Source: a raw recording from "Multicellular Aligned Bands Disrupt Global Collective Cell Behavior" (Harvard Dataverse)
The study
The authors confine primary pig aortic valve interstitial cells to circular collagen islands microcontact-printed on soft polyacrylamide gels (about 20 kPa), and study how the cells behave as a group. The cell type is inferred from the paper; the files are unlabelled.

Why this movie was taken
It is one of many untreated islands in standard medium (DMEM, 10% FBS), imaged about daily to record the ordinary course of culture; separate experiments used faster time-lapse or calcium depletion. Grey is 10x phase contrast, with no fluorescent marker shown. The island is nominally 400 µm across; scale is about 1 µm per pixel (inferred). There are four frames, culture days 1 to 4, at 0, 27.4, 50.8 and 80.1 h; day 1 is about 24 h after seeding. Per the paper, medium was changed every 48 h and a caspase dye (not shown) was added before imaging. Single cells cannot be followed between frames. The island was relocated and cropped each day, so position, focus and contrast vary; background was evened out, then one fixed contrast applied.

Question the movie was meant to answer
How, if at all, do the cells and their arrangement on the island change over the four culture days?

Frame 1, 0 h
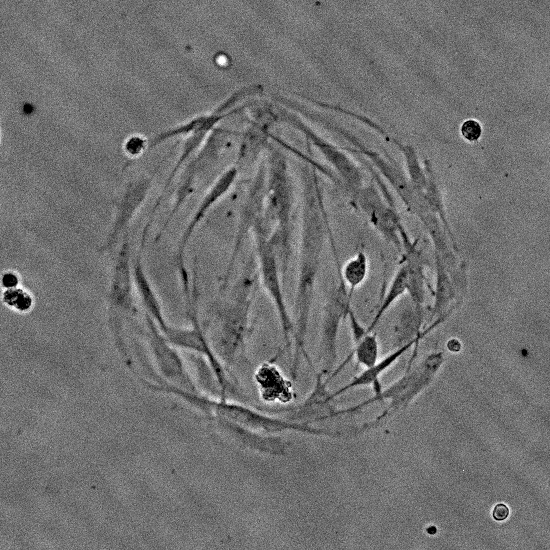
Aortic valve interstitial cells are the fibroblast-like cells that maintain the valve leaflet's collagen. On stiff or serum-rich substrates they are known to become contractile myofibroblasts, pulling through actomyosin stress fibres on integrin adhesions and on each other through cadherin junctions. Here collagen is available only within a circle, so cells can spread and pull there but find no anchorage on the bare gel outside. The experiment asks how a confined group with a free edge organises over days as tension, division and cell loss play out.

About a day after seeding, the cells have already attached, spread and filled out the island's outline, but they form a loose, mostly single-layered network rather than a packed sheet. Rim cells are long, thin and bent along the boundary, as expected where adhesion stops. Interior cells run mainly across the island and converge near one pole, with crossing processes and thinly covered areas between them; this shared axis probably reflects mutual alignment of elongated cells. A few thick, phase-bright-edged bodies on thin processes are poorly spread, and could be retracting, dividing or still settling. The dark clump on the island and the round bodies outside it are probably dead or unattached cells, though phase contrast alone cannot show viability.

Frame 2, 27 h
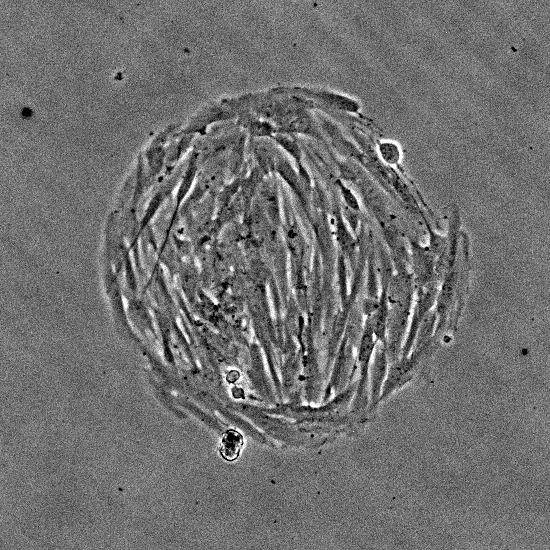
The cells have gone from an open network to a nearly continuous, crowded sheet within the same circular limit. Narrow bodies now lie side by side where thinly covered areas were. Serum-driven division is the likely main source of the added cells, with further spreading and late attachment possible; no division can be followed across this gap.

Crowding has kept the earlier axis and made the pattern two-ended. Interior cells still converge on the earlier pole, and they now also converge on the opposite one, where they meet a curved band of rim cells almost end-on. This spindle-like layout is the expected compromise when elongated cells align with neighbours but must lie along a circular edge: in other spindle-shaped cells on discs, alignment is described with two orientation defects on opposite sides of the centre (PMC8767198).

The sheet is probably also under contractile tension: one stretch of its edge has pulled in by roughly 20 µm and straightened into a chord spanned by thin strands, perhaps a local retraction from the collagen border. The round cell there could be dividing or detaching. The thick, poorly spread interior cells are no longer recognisable, and dark granules in one disordered patch may be debris or vesicles.

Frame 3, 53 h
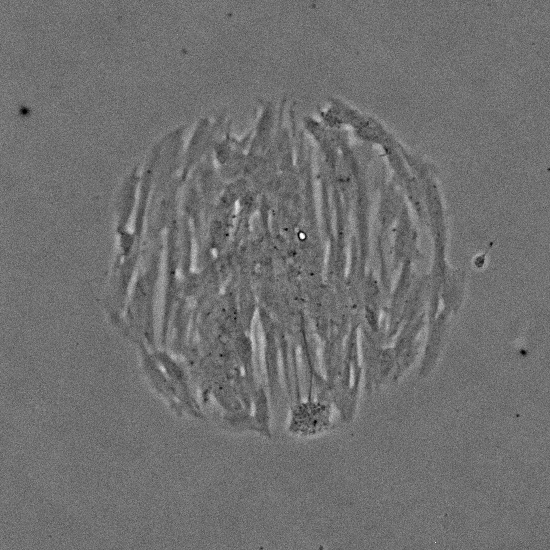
The cells have settled into a more uniform alignment, with one axis now running across most of the island. The spindle that converged on both poles has opened into nearly parallel cells: its two sides, about 30° apart a day earlier, now differ by less than 10°. At both poles the curved rim band has largely gone, so cells meet the border end-on and leave a ragged edge. Rim-following cells persist along the flanks, where the edge and the shared axis coincide. Mutual alignment under crowding and contractile pull has probably outweighed edge guidance at the poles, though loss of rim cells there would look similar. In confined rat fibroblasts, rim cells also turn from edge-following to end-on within two days, and this needs contractility and cell-cell adhesion but not division (PMC8478414); there they turn all round the rim, whereas here only the poles change, which points to the shared axis as the driver.

The straightened chord has filled back to a curved, cell-lined border, so that retraction was local and reversible. Its round cell is no longer recognisable, and a dark, granular strip of rim cells lies close to its place. A similar granular mass sits at the former band's pole, flanked by thinly covered gaps; both may be thick, contracted cells, or dying ones. Softer contrast makes the indistinct centre unreliable evidence of cell loss or flattening.

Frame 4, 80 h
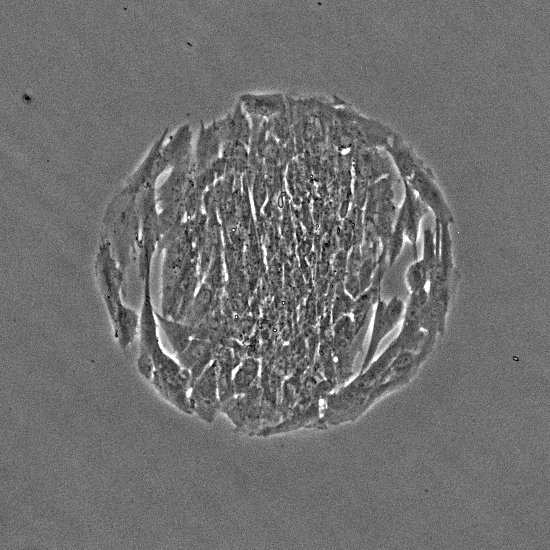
The sheet has begun to part along both flanks: lens-shaped gaps now lie between a dense core and a peripheral band, which stay joined around the poles and between the gaps. Core cells are packed and granular and still mostly share the earlier axis. Long tapered cells and thin strands run lengthwise beside the gaps, tied into the sheet at their ends, and the gap edges curve inward into the tissue, as expected of cells under tension. The core may be contracting inward while rim cells stay anchored at the collagen edge; in other confined fibroblasts, soft substrates let the sheet retract and gather at the centre (PMC8478414). Local cell loss could also open such gaps, and no force is measured here.

Where the dark granular mass lay, and along the flank beside it, rim-following cells line the border again, with broader, polygonal neighbours just inside. The mass itself is no longer recognisable, whether by detachment, dispersal or respreading of its cells. Edge guidance at that pole has thus come back only in part, and the opposite pole still lacks it, with cells meeting the border end-on. The crowded centre argues against lasting cell loss there, though sharper contrast exaggerates its texture. Division may still be adding cells, and the granules could be vesicles or debris.

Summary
Valve interstitial cells pull on collagen through adhesions and on neighbours through junctions, while the circular collagen edge limits where they can anchor. At 0 h, about a day after seeding, spread cells formed an open network, with rim cells bent along the border and interior cells converging near one pole. By 27 h a crowded, nearly continuous sheet had replaced it, probably mainly through division; it kept the axis but now converged on both poles, and one edge stretch had straightened, perhaps by retraction. By 51 h that edge had refilled and the spindle-like pattern had opened into nearly parallel cells, many meeting both poles end-on, with a granular mass at one pole. By 80 h the mass was no longer recognisable, rim-following cells had partly returned at that pole but not at the other, and flank gaps lay between a dense, granular core and a peripheral band. Taut-looking cells running beside the gaps suggest tension in the sheet, although local cell loss could also open them. Force, division and death were not directly observed.

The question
This movie answers the question partly. The cells became much more crowded between 0 and 27 h, then changed arrangement within a roughly constant circular limit. Interior alignment became more parallel by 51 h and largely persisted at 80 h, while rim alignment was lost at the poles, then partly restored at one, and held on the flanks throughout. The sheet did not settle into a steady state: by 80 h it had opened along both flanks. Daily sampling cannot separate migration, division, contraction and loss, and variable contrast makes the centre at 51 h unreliable. In three sister islands the centre also became crowded and granular with a shared axis, and gaps or edge bites were present by day 4. Cells stood end-on at both poles on one of them by day 3, while the other two kept or regained mostly edge-following rims, so that feature varies.

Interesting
First, the 80 h gaps here run roughly parallel to the cells, on the flanks rather than the poles. The sheet may be weaker between cell sides than along their length, but a sister island lost a large bite of its edge where cells met it end-on, and another opened rounded holes around its periphery, so this is no general rule. Confidence is moderate for the pattern in this island, low for the cause; traction microscopy, cadherin staining and myosin inhibition before gaps form would test it.

Second, the interior axis stays within about 11° from 0 to 80 h despite crowding and edge rearrangement; recurring spots on the surrounding gel show the view was not rotated over the first three visits. Early alignment may template later order, perhaps through aligned matrix. One sister island kept its axis comparably, but the sparsest did not have a stable axis until it filled. Confidence is fairly high for persistence here, low for memory. Labelled-cell tracking, fibronectin imaging and reseeding onto decellularised islands would test this.

Third, cells near one pole become broader and polygonal by 80 h, next to elongated core cells. This could reflect lower local tension, a different activation state or recolonisation where the mass had been; confined rat fibroblasts also turn from spindle-shaped to more compact as they stop moving (PMC8478414). Confidence is moderate for shape, low for state; time-lapse with α-smooth muscle actin and junction staining would distinguish these.

